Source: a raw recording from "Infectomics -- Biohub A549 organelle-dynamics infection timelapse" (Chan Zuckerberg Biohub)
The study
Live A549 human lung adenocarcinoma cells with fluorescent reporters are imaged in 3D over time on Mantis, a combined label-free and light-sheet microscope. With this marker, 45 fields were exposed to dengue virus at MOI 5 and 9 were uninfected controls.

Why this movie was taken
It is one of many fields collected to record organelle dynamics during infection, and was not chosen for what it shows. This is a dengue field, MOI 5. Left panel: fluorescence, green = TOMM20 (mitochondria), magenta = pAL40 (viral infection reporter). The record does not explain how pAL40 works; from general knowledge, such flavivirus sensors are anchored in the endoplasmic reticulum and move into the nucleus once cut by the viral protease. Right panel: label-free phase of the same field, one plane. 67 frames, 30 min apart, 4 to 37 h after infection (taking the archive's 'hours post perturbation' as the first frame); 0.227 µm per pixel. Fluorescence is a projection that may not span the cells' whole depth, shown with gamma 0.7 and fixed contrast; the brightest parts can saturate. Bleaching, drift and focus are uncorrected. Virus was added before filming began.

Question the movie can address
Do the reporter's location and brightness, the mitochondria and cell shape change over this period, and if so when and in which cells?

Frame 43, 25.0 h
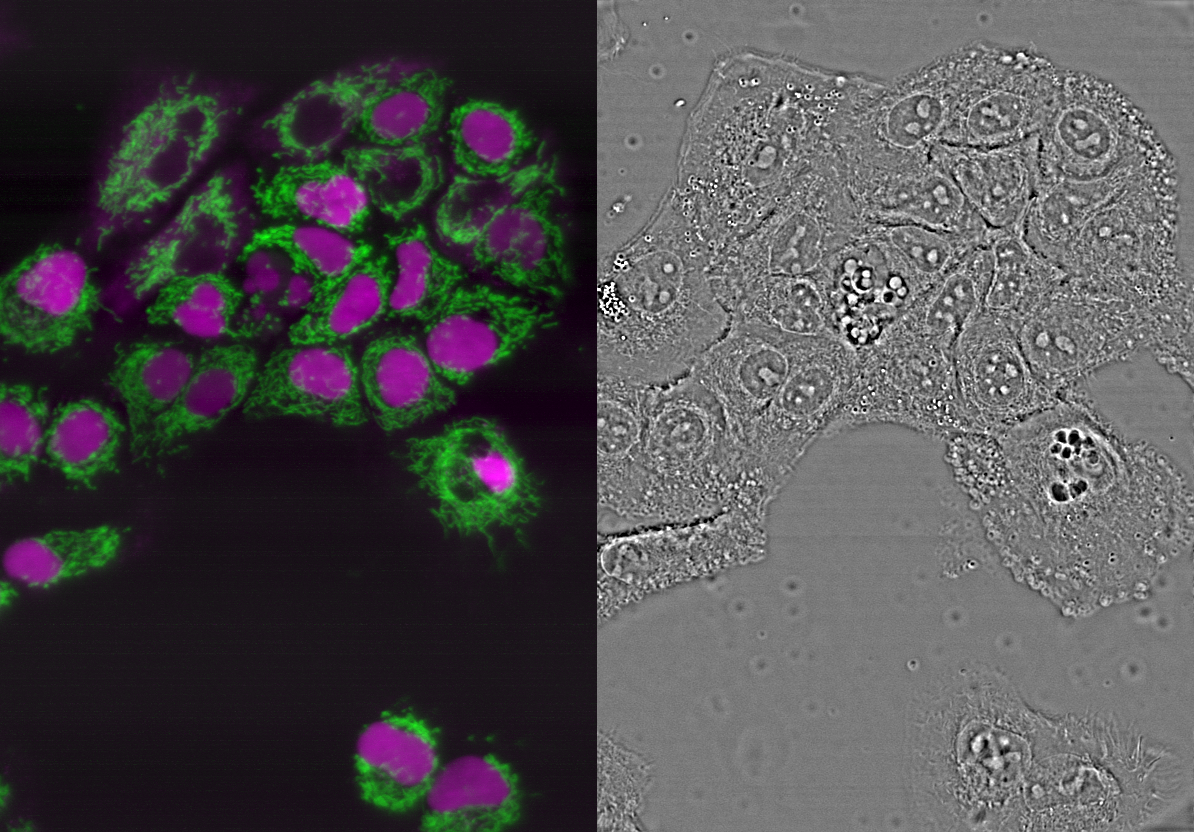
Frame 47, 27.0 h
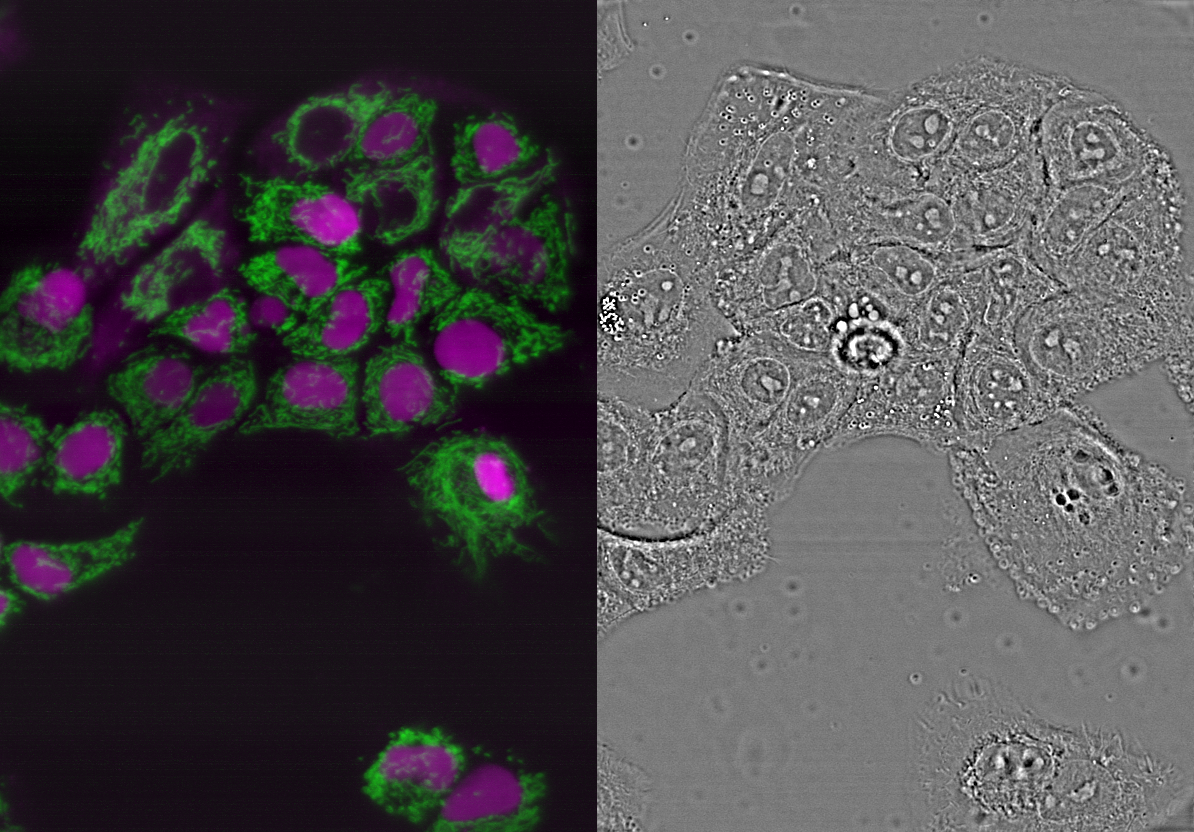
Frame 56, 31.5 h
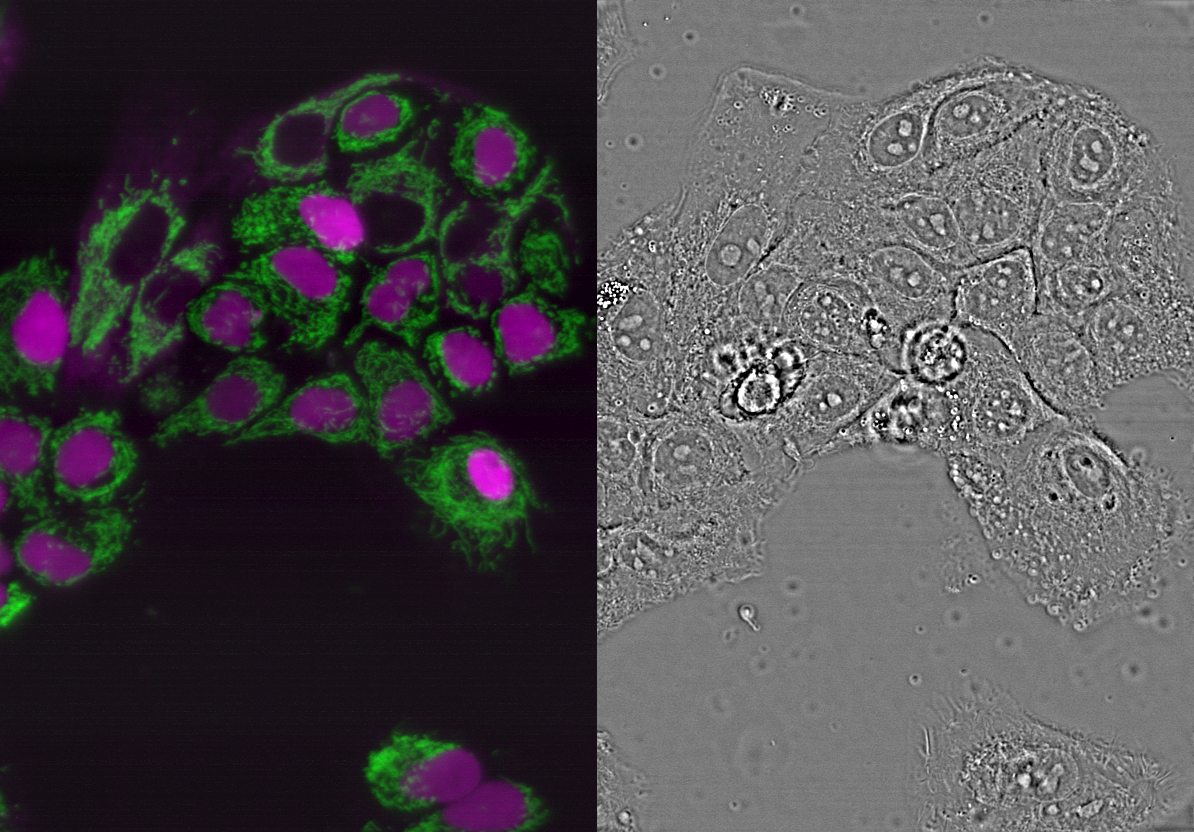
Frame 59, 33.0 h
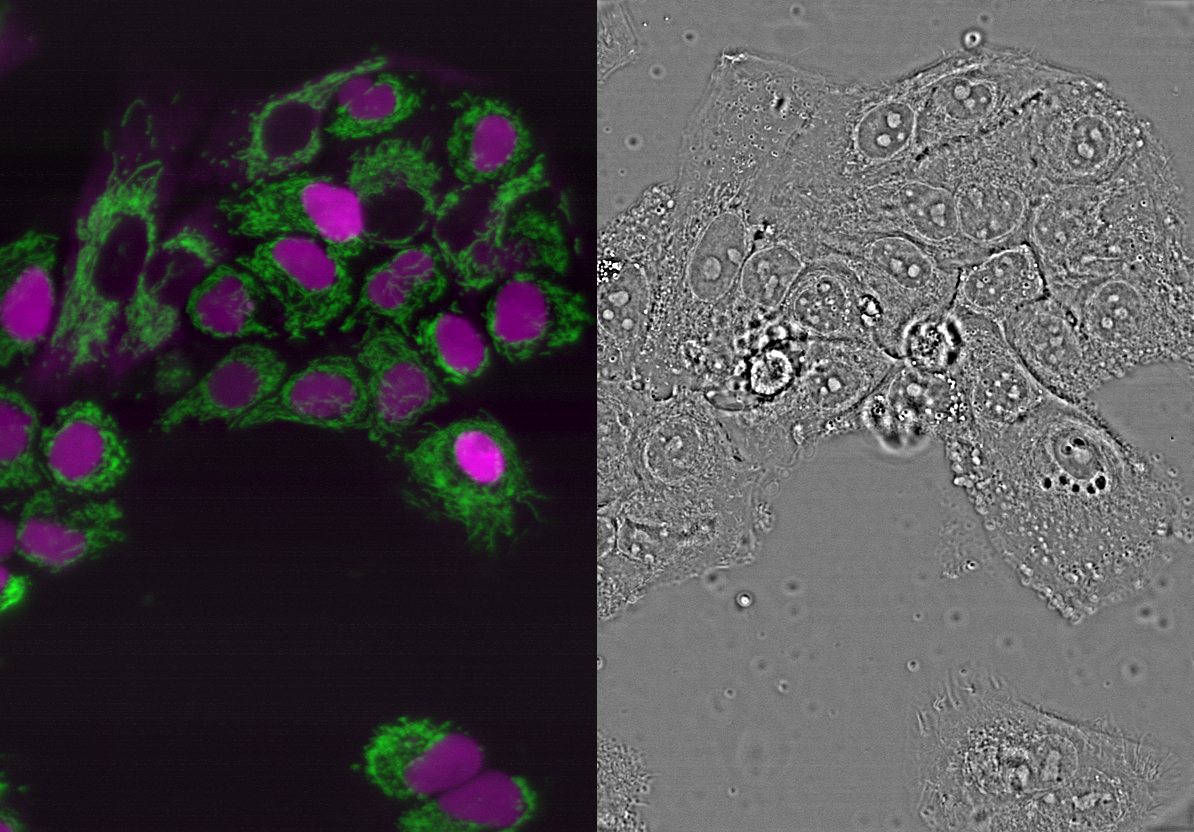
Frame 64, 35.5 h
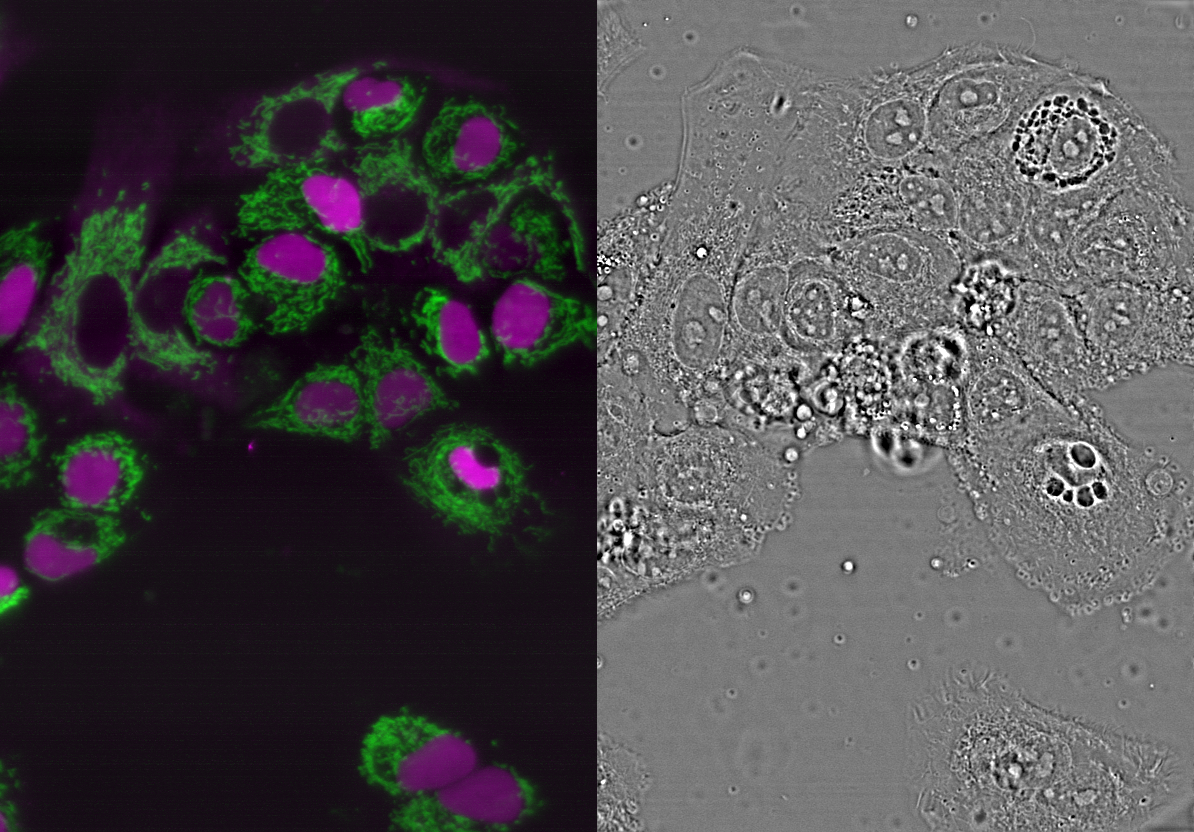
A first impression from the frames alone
Perinuclear vacuole ring behaves as a transient pulse, one cell at a time. Seen: vacuoles appear around or beside the nucleus, swell and shrink within a few hours in several reporter-positive cells at different times (about 23-27, 27-31 and 34.5-37 h, with the last cell starting as the previous one recovers). In the isolated and upper-right cells the ring closely encircles a nucleus whose pAL40 persists. Known: flavivirus-associated vacuolation is usually described as progressive, ending in death. Inference: a reversible osmotic or membrane-flux event, such as macropinosome or endosome swelling through PIKfyve imbalance or transient ER dilation, could be a survivable stage. None of the six dying cells showed a clear ring beforehand.

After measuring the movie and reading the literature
Dengue-infected cells fill with vacuoles, some clear
In 5 of 13 vacuole-filled cells that I followed in three dengue-exposed fields, fluid-looking bubbles around the nucleus swelled and vanished within about two to five hours, although one of the five died about three hours later; no such ring or foam was found in three uninfected fields from a single well.

What is missing comes first. Nothing here tests which organelle swells, and infection as the cause rests on three uninfected fields from one well. I did not compare reporter-positive with reporter-negative cells. 

Flaviviruses are known to make cells fill with vacuoles, usually described as a step toward death. The first reader proposed that here they come and go. In the isolated sister cell they do: vesicles appear around the nucleus at 27 h, form a ring by 28 h and are nearly gone at 30.5 h; dark area goes from about 25-30 to 84 and back to 28 um2. The upper-right cell has mostly, not fully, deflated at 37 h. The other two named cells do not fit: the vesicle-rich cell has a few vacuoles that recur from about 9 h and are largest at the end, and the bright-nucleus cell has only begun. Three cells overlap at the end, so it is not one cell at a time. 

Across three dengue fields I followed 13 whole vacuolated cells by eye, unblinded. Five cleared in about 2-5 h, one mostly deflated, one was recurrent, five were unresolved when filming ended and one, a multinucleate cell, died while vacuolated. The clearest recovery, a B3 cell foamy from 28.5 h and clear by 33 h, blebbed at 36 h. Clearing is therefore real, but 'survivable stage' is too strong. The reporter was nuclear and bright in all seven cells checked. 

Three uninfected fields showed no ring or foam among their strongest hits. Dark-blob area rose three- to six-fold in dengue fields; in controls it rose 1.2-, 1.2- and 1.7-fold, and corpses contribute. 

Could the display make this? Phase is one plane, so vacuoles could leave it, and neighbours show some shared contrast change. But growth is stepwise, and matching holes open in the TOMM20 projection of the vesicle-rich and B3 foam cells. TOMM20 changed little in the upper-right cell. Frames 30 min apart can miss shorter pulses. 

ER dilation fits the flavivirus literature; endolysosomal swelling fits the speed of reversal; uptake from lysed neighbours, as with BK polyomavirus, fits two cells but not the isolated one. 

The archive has no paper and its record does not mention vacuoles. The nearest paper opened is a review listing dengue as vacuolating. What is left as new is completed reversal in single living cells; the key Zika paper could not be opened. Useful tests: ER, LAMP1 and dextran labels, and a blinded count of pulses and fates over all 54 fields.

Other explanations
1. ER dilation of the paraptosis-like flavivirus kind. For: described for Zika, presumed for dengue and West Nile; mitochondria squeezed into the walls between vacuoles. Against: usually tied to death; no ER marker; no clear pAL40 rim. About 0.45. 
2. Endolysosome or macropinosome swelling (PIKfyve-like or osmotic). For: drug-induced swelling of this kind reverses within 8 h of washout; discrete enlarging vacuoles in the vesicle-rich cell. Against: no marker, no perturbation. About 0.4. 
3. Uptake from a lysed neighbour, as in BK polyomavirus. For: the first A4 ring cell touches a cell that died two frames earlier; the upper-right ring starts in the frame where a nearby cell dies. Against: the isolated cell has no visible dying neighbour; timing was not tested statistically. About 0.1. 
4. Single-plane focus artefact. For: one phase plane; some shared contrast change. Against: stepwise growth, smaller neighbour change, TOMM20 holes in the vesicle-rich and B3 foam cells. TOMM20 changed little in the upper-right cell, so there the independent support is missing. Under 0.05. 
5. Lipid droplets. Against: dark phase, opposite sign to bright granules, large size changes in 30 min; no lipid stain. Under 0.05. 
6. Light damage or ordinary A549 vacuolation. For: isolated dark vacuoles in controls. Against: no ring or foam in three control fields; but these are one well. About 0.15 (overlaps 1 and 2 as a trigger).

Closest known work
Nearest opened: PMC5342458 (review, passages). Same: dengue and West Nile induce vacuoles, presumably from the ER. Differs: classes virus-associated vacuolation mainly as irreversible, and transient vacuolation as dependent on an inducer; no single-cell dengue time course in the passages read. 
PMC11581322 (opened, passages): transient virus-induced vacuolation, live imaging, endolysosomal, also near lysed cells. Differs: BK polyomavirus, early wave at MOI 100 or more, kidney cells. 
PMC7508361 (opened, passages): Zika-infected myoblasts with strong vacuolation at 48 h by EM; no reversal. 
PMC9555206 (opened, passages): Zika vacuoles in neural progenitors by EM; no single-cell time course. 
PMC10803372 (opened, passages): endolysosomal vacuolation reversing after drug washout; no virus. 
PMC8121593 (abstract only): dengue vacuolation in monocytes. 
PMC5470047 (Monel 2017, Zika massive vacuolization): not in the open collection; whether it shows reversal is unknown. 
LEFT AS NEW: completed reversal in single living dengue-exposed cells, in 5 of 13 followed.

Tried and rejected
- Whole-field dark-blob detector as a ring counter: rejected because it also picks corpses and mitoses; one control rose 1.7-fold. Kept only as support. 
- First nuclear pAL40 tracker on the isolated cell (area 170 -> 51 um2): rejected as threshold/segmentation error; the replacement merges the two touching nuclei in many frames. 
- Fixed-ROI area before about 20 h: peaks come from mitosis or movement through the ROI; only late values with matching images used. 
- Not done: blinded event census over all fields, reporter-positive against reporter-negative comparison, statistical test of neighbour death timing, phase volumes. 
- Five other movies opened, the limit. Two more decoded folders were listed in the sandbox; not used. 
- Possible repeat of the first A4 ring at f50-51: not counted, a corpse lies over the cell.

